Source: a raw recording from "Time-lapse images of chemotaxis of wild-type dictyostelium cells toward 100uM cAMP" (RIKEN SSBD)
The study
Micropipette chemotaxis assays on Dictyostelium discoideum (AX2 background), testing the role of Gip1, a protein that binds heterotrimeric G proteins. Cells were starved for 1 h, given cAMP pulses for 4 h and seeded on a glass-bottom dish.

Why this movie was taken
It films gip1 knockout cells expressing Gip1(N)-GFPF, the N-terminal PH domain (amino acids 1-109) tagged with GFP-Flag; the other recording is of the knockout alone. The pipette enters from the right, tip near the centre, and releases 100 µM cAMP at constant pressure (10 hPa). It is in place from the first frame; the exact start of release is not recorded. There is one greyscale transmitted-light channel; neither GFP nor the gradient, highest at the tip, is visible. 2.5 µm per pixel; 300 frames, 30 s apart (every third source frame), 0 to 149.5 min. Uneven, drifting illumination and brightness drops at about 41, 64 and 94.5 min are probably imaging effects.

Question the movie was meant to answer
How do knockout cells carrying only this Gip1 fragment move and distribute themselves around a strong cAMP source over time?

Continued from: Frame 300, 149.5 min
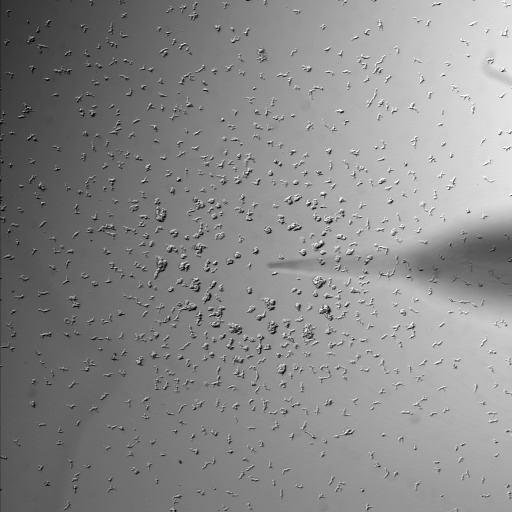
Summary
Starved *Dictyostelium* cells sense cAMP through cAR1 and G proteins, which bias actin assembly toward the source. In other work, Gip1 holds G proteins in the cytosol and supplies them to the membrane, extending sensing to high cAMP (PMC6219514). Here, a slight inward drift (about 0.9 µm/min) from all sides in the first two minutes fades by about 5 min. Slow crawling with reversible contacts follows, without clear direction until roughly 50 min. Inward migration then builds in the outlying cells: about 2 µm/min around 60 min, 4 by 90 min and 5–6 from 100 min on, as the cells also speed up. The area covered by cells rises about 2.5-fold by 140 min, so recruits probably enter from outside. The belt they form tightens, its crest moving from about 360 µm from the tip at 113.5 min to about 200 µm at 149.5 min, and breaks into clumps. Within about 250 µm the inward movement stays weak. One cell passes under the opening at about 47 min without stopping, and about ten cells or clumps lie within 125 µm both at 94 min and at the end. Guidance at a distance that fades near the source fits saturation without Gip1's G-protein reserve, though the movie shows no molecules.

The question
The movie answers partly. These cells remain motile, converge late from all sides and slow into a contracting ring of clumps instead of gathering at the tip. The knockout-alone recording shows the same sequence: a brief early drift, its loss, late convergence and a ring of clumps. The fragment therefore gives no evident rescue. In other work under the same pipette settings, knockouts with full-length Gip1 reached the source (PMC6219514). The two recordings also differ: the knockout cells migrate faster far out (about 8–9 against 5 µm/min), and their ring has an emptier centre. With one recording each, that cannot be assigned to the fragment. Fragment expression, the gradient and release timing are unseen.

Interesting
1. Direction is present briefly, lost, and returns after some 50 min (confident about the movement, not the cause). Rising cAMP may first guide and then saturate the cells; phosphodiesterase, adaptation or continued development could restore sensing. Varying starvation time, inhibiting phosphodiesterase and imaging a co-released dye would separate them.

2. Inward speed falls steadily toward the tip and cells clump there. This could mark where sensing saturates, with adhesion, relay and crowding building the clumps (moderately sure). Lowering pipette cAMP should shrink the ring if saturation sets it; blocking relay with caffeine, or adhesion genetically, would test clumping.

3. Some pale discs regain texture and protrusions, one after more than 40 min. This may be temporary loss of polarity or attachment (low confidence). Interference reflection imaging with actin and viability markers would distinguish detachment, swelling and death.

